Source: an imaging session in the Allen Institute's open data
# Coherent and noisy motion favour somatostatin interneurons in different visual areas

When dots across a screen drifted the same way, the somatostatin interneurons in one visual area of this mouse, PM, became active. Occasionally they erupted together, and the largest eruptions usually came with a flick of the eye. When four dots in ten moved at random, most of these cells barely responded, while a few somatostatin cells in a second area, RL, responded strongly. Those in primary visual cortex cared much more about size, and responded best to a small patch of dots on an empty screen. One class of inhibitory neuron, watched in four areas at once, favoured a different kind of scene depending on where it sat.

## The cells and the experiment

Somatostatin (SST) interneurons mainly inhibit the dendrites of pyramidal cells. Their excitatory input comes largely from nearby pyramidal cells, through synapses that strengthen during rapid firing, so a few bursting neighbours can recruit them (Berger and colleagues, 2010, in rat slices). In the classic account they pool activity over a wide stretch of cortex, grow more active as a stimulus grows, and thereby suppress pyramidal responses to large stimuli (Adesnik and colleagues, 2012).

This Allen Institute OpenScope session followed SST cells in a 15-week-old male mouse for 69 minutes, using two-photon imaging of the calcium indicator GCaMP6f. It covered two depths, between 116 and 230 µm, in each of four areas. There were 75 distinct active cells: 19 in primary visual cortex (V1), 26 in the posteromedial area (PM), 19 in the lateromedial area (LM) and 11 in the rostrolateral area (RL).

Small gratings first mapped receptive fields. Full-screen gratings then excited 68 of the 75 cells. The main experiment was 2,024 one-second displays of bright moving dots on black, separated by half-second gaps. The dots filled a small central patch, or a uniform wide field, or both, with patch and surround moving in different directions. "Wide field" covers the last two kinds, and three quarters of such displays contained a patch. "Coherent" means that all dots within a region moved together, "noisy" that 60% did, and "random" that none did. Responses are percentage changes in fluorescence (ΔF/F) from just before onset, averaged from 0.3 to 1 second unless stated otherwise.

The mouse had no task and was moving on its wheel in 95% of dot trials, typically at 7 cm/s. The dots steered its pace: it reached 11.5 cm/s with leftward wide-field flow and 6.7 cm/s with rightward flow. Its speed and pupil size were nearly the same for coherent and noisy dots.

## PM cells strongly prefer wide-field motion that is coherent

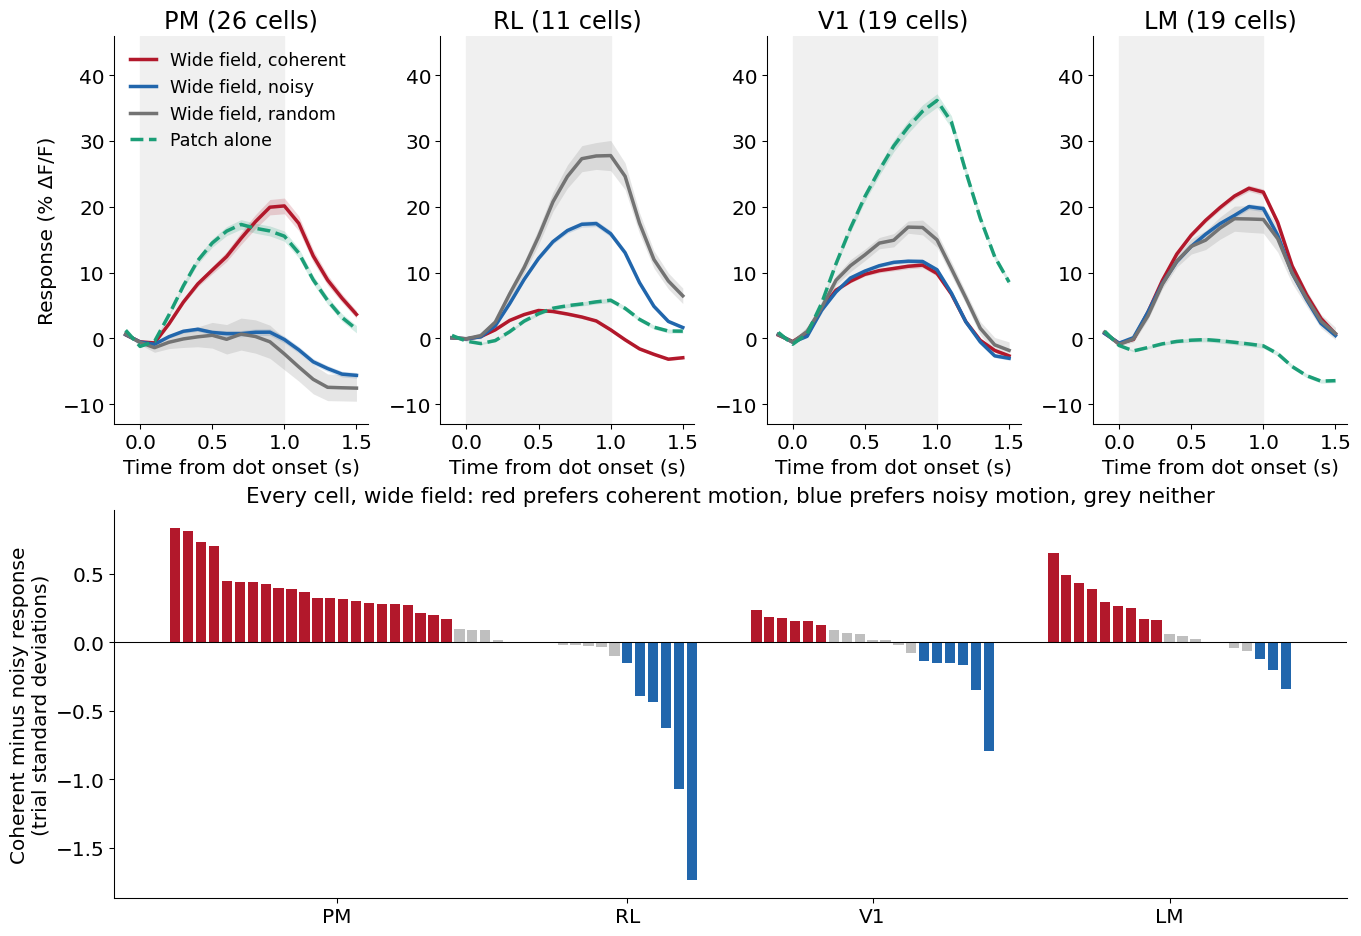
Coherent wide-field motion raised the PM cells by 14% on average. Noisy motion raised them by 0.8%, and random motion not at all. Calcium fading from the previous display hides a small response, however: when that display had left PM quiet, the three figures were 18%, 4% and 3%. Of the 26 cells, 22 reliably preferred coherent to noisy motion and none preferred the reverse. The difference appeared within about 0.2 seconds and kept growing until the dots vanished. It held at both depths and for all eight directions. By comparison, V1 cells divided evenly, six each way. LM cells leaned mildly towards coherence, nine against three, but averaged 15 to 18% at every level.

One very active cell (155% against 37%) inflates the PM average, but the other 25 still gave 8% against roughly zero. The preference survived allowance for running, pupil size and gaze. It remained in 21 cells on trials without rapid eye movements, and in 20 when the glow of the surrounding tissue was fully discounted.

Coherence mattered only for wide fields. The small patch alone raised PM by 13 to 16%, even when its dots moved at random. Seven cells supplied most of this response, and either kind of surround suppressed them. A noisy surround cut their response from 44% to zero, and a coherent one from 49% to 9%.

Excitatory neurons in PM are known to follow motion coherence more strongly than those in V1 or LM (Sit and Goard, 2020). The surprise here is the steepness, since a 60% majority of dots achieved little more than random motion. A plausible mechanism is that competing directions suppress one another among pyramidal cells, and that the strengthening synapses onto SST cells turn a graded difference into something like a threshold. No coherence between 60% and 100% was shown, so the position of any threshold is unknown.

## Several RL cells prefer disorder

RL ran the other way. Six of its 11 cells preferred noisy to coherent motion, and none preferred coherent. Three cells, 155 to 325 µm apart, supplied most of the effect. They rose by 66% for random dots, 41% for noisy dots and only 7% for coherent dots, and they favoured noise in every direction. The same three stood out in separate halves of the trials. The 11 RL cells together distinguished noisy from coherent motion on 85% of held-out single trials, and the best one alone on 83%. The PM cells managed 72%, no better than those in LM.

This is unexpected, because excitatory activity in RL has been reported to rise moderately with coherence (Sit and Goard, 2020). Nor do the three cells simply dislike uniform motion: full-screen gratings raised them by 43 to 144%.

One guess is that they sum inputs tuned to many directions, so that a mixture of directions recruits more inputs than a single one. Another is that they respond to the local flicker of erratic dots. Either way, they would inhibit RL dendrites more strongly as dot motion becomes less reliable. One V1 cell behaved much like them, so the property is not exclusive to RL.

## PM cells burst together, often around eye movements

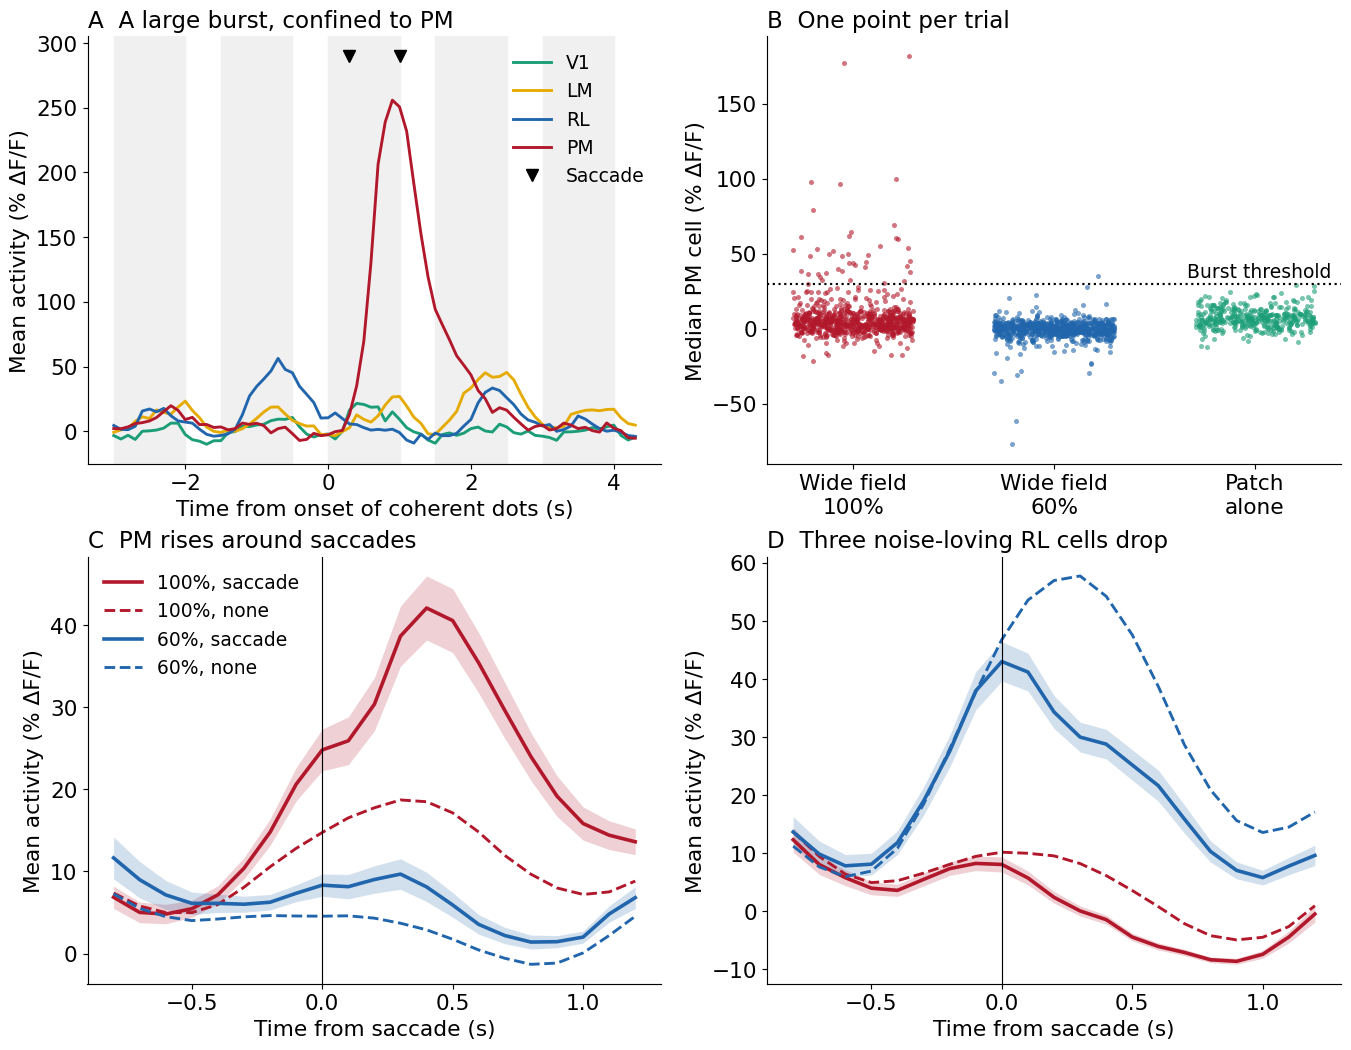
The PM response was very uneven from trial to trial. On 42 trials the median PM cell rose by more than 30% near the end of the stimulus, which is what "burst" means here. Of these, 41 fell among the 792 coherent wide-field trials, one among the 792 noisy trials, and none among the 396 patch trials. Bursts formed the long tail of a continuous range of sizes, and 16 patch trials did pass 20%. About half the bursts came in the first ten minutes. Rightward flow produced 18, and equally frequent leftward flow only one.

In a burst the PM cells rose by 110% on average, against 13% on other coherent trials. The largest reached about 320%, more than any grating evoked. Typically half the cells took part strongly, at both depths, while V1 and LM carried on almost as usual.

The mouse made 462 saccades, or rapid eye movements, during the 50 minutes of dots, 82% of them in one horizontal direction. A saccade in that direction accompanied 12 of the 17 largest bursts, where about five would be expected from the flow direction and time in the session. During coherent flow, PM activity stood at 42% shortly (0.4 seconds) after such a saccade, compared with 19% at the same moment of matched trials without one. During noisy flow the figures were just 8% and 3%. Saccades in the opposite direction brought no increase during the dots.

The common saccades had the reverse effect on the three noise-preferring RL cells, whose activity during noisy flow was 29% after one and 54% without. Movement of the brain is an unlikely cause, because bright inactive structures in the RL images changed by only about 1%.

The link has limits. Of the 41 bursts during coherent flow, 24 had no detected saccade. PM activity began to climb about 0.2 seconds before the eye moved, and jerks of the wheel also predicted large responses. During receptive field mapping, saccades in either direction raised PM activity by about 15%, so neither coherent flow nor one saccade direction is required. Mouse V1 is known to receive a saccade signal from the pulvinar nucleus of the thalamus (Miura and Scanziani, 2022). A similar signal, perhaps tied to an attempted turn of head and body, could push an already excited PM network into a burst. The image shift caused by the saccade could also contribute.

## V1 cells respond more to a patch than to a whole field

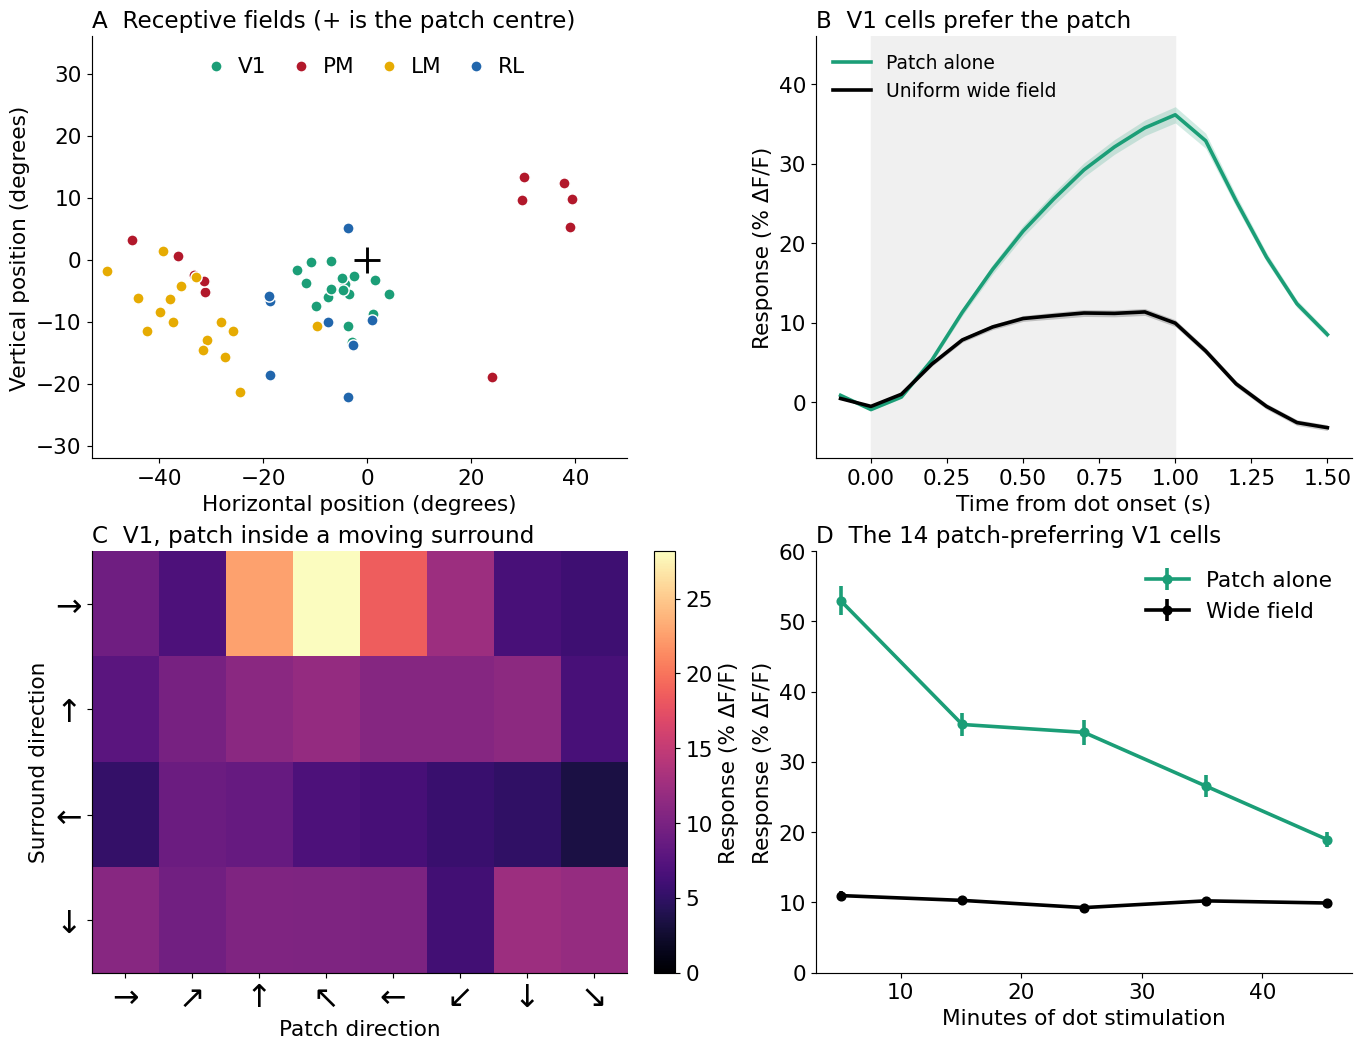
The V1 cells looked almost directly at the patch. Seventeen had measurable receptive fields, typically 17° wide and 8° from its centre. They might have been expected to respond more as the dots spread across the screen. Instead, V1 cells averaged 26% for the patch and 10% for the uniform wide field. Fourteen of the 19 preferred the patch and four the wide field. In those 14 the patch led almost from the start, and its response kept climbing after the wide-field response had levelled off. The preference held during both slow and fast running.

LM's receptive fields lay about 35° from the patch, which largely missed them, and 17 of its 19 cells preferred the wide field. This fits the finding that some V1 SST cells are themselves suppressed by large stimuli when these are well centred, whereas off-centre cells prefer large stimuli (Dipoppa and colleagues, 2018). The surround may act by withdrawing the local excitation on which SST cells depend. If so, the patch-preferring V1 cells are more likely to be following surround suppression than causing it.

Size was confounded with brightness, however. The screen stayed nearly black on patch trials and the pupil widened, so light adaptation may contribute. Darkness alone did not drive the patch-preferring cells, which were quiet through two minutes of black screen.

PM does not fit the centring rule. Its seven strongly patch-driven cells preferred the patch even to coherent wide-field flow, yet all 11 measurable PM receptive fields, including four of theirs, lay 30 to 45° away from it. The fields formed two groups on opposite sides of the screen, belonging to cells on opposite sides of the imaged tissue. This site may therefore straddle a border with a neighbouring area, and its cells may gather dot signals from far beyond the regions that small gratings reveal.

## A few V1 cells detect one particular clash of motion

A patch moving against its background is a cue for an object. The patch's direction within a coherent surround mattered to nine of the 19 V1 cells, but to only one of the 56 cells elsewhere, few of which looked at the patch.

V1 cells did not signal conflicting motion in general. Of 28 pairings, three stood out, all with a rightward surround and a patch moving up, up-left or left. These evoked 23% on average, against 9% for uniform rightward flow, and they ranked highest in both halves of the trials. The mirror-image pairings did almost nothing (8% against 6%). Opposed motion gave no advantage with any of the other three surround directions.

Three cells produced the increase. The strongest rose by 158% for its favoured pairings, compared with 13% for uniform flow and 15% for the same patches in other surrounds. It also favoured those directions when the patch appeared alone (110%, against 65% for the opposite ones). In the first 20 minutes, the favoured patches drove it equally with and without the rightward surround (153% and 149%). The pairings pulled ahead only as the response to the lone patch faded.

The simplest explanation combines a mild direction preference with surround suppression that is lifted for one surround direction. Another is geometric. A receptive field lying across one edge of the patch would see dots converging under one pairing and separating under its mirror image, and these SST cells may pool pyramidal cells that respond to such a boundary.

## The V1 patch response fades much more than the wide-field response

Over 50 minutes, the 14 patch-preferring V1 cells lost nearly two thirds of their patch response, which fell from 53% in the first ten minutes to 19% in the last ten. All but one clearly declined. Their responses to the four times more frequent wide-field displays went from 11% to 10%, or from 14% to 10% when no patch response lingered from the previous trial. A four- to fivefold preference for the patch thus shrank to twofold.

Fading of the indicator cannot readily explain this, as resting fluorescence fell by less than 5%. The mouse slowed from about 8 to 6 cm/s and its gaze drifted by about the size of one saccade. Yet the decline persisted at matched running speed (53% to 20%) and matched gaze (58% to 23%). The four patch-preferring RL cells did not decline, whereas the PM response to coherent flow halved.

Over days, familiar gratings come to drive layer 4 SST cells more strongly (Hayden and colleagues, 2021). These more superficial cells changed in the opposite direction within an hour. Perhaps an isolated moving object initially draws extra excitation, for example through feedback from higher areas, and this wanes with repetition. A slow change in the animal's engagement could look the same.

## Cells fluctuate with their own area

When an identical stimulus was repeated, cells in the same area tended to reach high or low activity together, with a mean correlation of 0.22. Between areas the correlation was only 0.02. A single brain-wide arousal signal therefore explains little of the rapid variation in this almost constantly walking mouse.

The reach of this sharing differed. In V1 the correlation fell from 0.19 for cells less than 100 µm apart to 0.07 beyond 250 µm. In PM it fell from 0.36 to 0.26, or from 0.29 to 0.18 without the bursts, so distant PM cells were about as alike as close neighbours in V1 even on ordinary trials. LM and RL showed no trend with distance. Depth made almost no difference in V1 or PM, but LM cells correlated at 0.25 within a depth and 0.06 across depths.

The likely source is shared excitation, from small neighbourhoods in V1 and from a broader network in PM. Scattered fluorescence may inflate the values within an area.

## Cells that mark endings, and one that ignores gratings

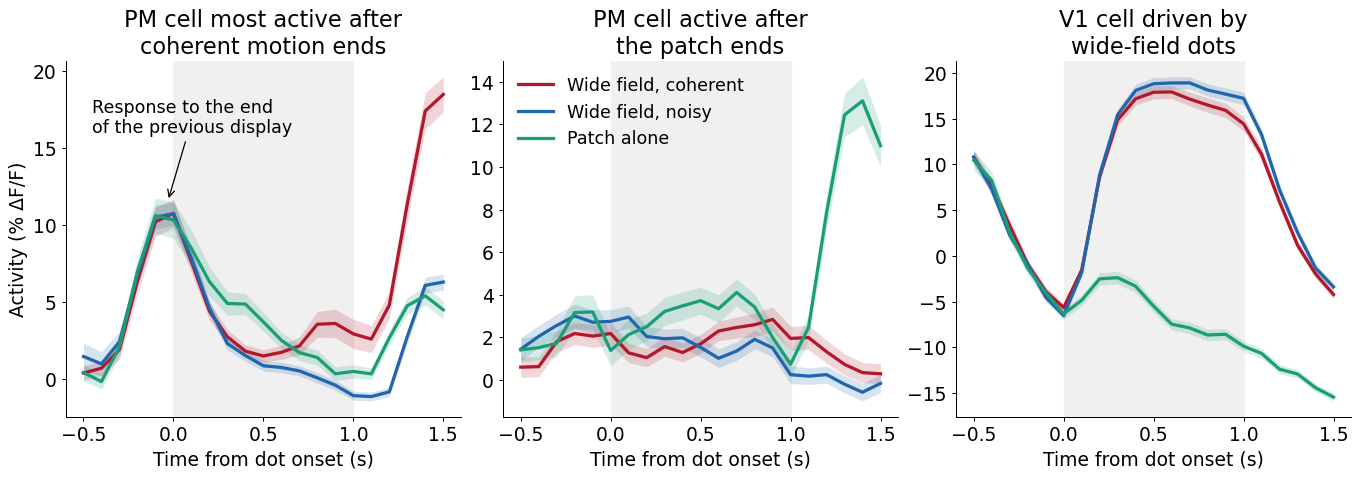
Two PM cells became active when dots disappeared. The first rose 0.2 to 0.5 seconds after every kind of display, on average by 13% after coherent flow and 6% after noisy flow. That response then decayed through the next display, to about the cell's level in darkness. The second rose by about 10% after the patch ended, and not after wide fields. Each thus carried a trace of what kind of stimulus had just stopped. Release from inhibition, or input from pyramidal cells that respond to endings, could produce this.

Convincing suppression below rest was scarce. Several LM cells dimmed during patch trials, but calcium decaying from the previous trial could account for that too.

One V1 cell reversed the preferences of its neighbours. Wide-field dots raised it by 20%, while the patch gave no sustained response and full-screen gratings gave none at all. A cell only 57 µm away preferred the patch fivefold. The odd cell may respond to overall brightening, which dots on black produce and gratings on grey do not. It may also belong to a different subtype, as this mouse line labels some fast-spiking interneurons (Hu and colleagues, 2013).

## What this adds up to

In this mouse, the structure of visual motion shifted the balance of SST activity between areas. PM favoured coherent over noisy flow, a few RL cells favoured disorder, and V1 favoured a small isolated stimulus, while LM responded to any wide field of dots. The differences were large and repeated over hundreds of trials. Each area was sampled at only one site, however, and the sites viewed different parts of the screen, so area and visual position cannot be fully separated. Pyramidal cells were not recorded. The simplest working hypothesis is that each SST population reflects what its local excitatory network responds to most strongly, and returns dendritic inhibition in those same conditions.

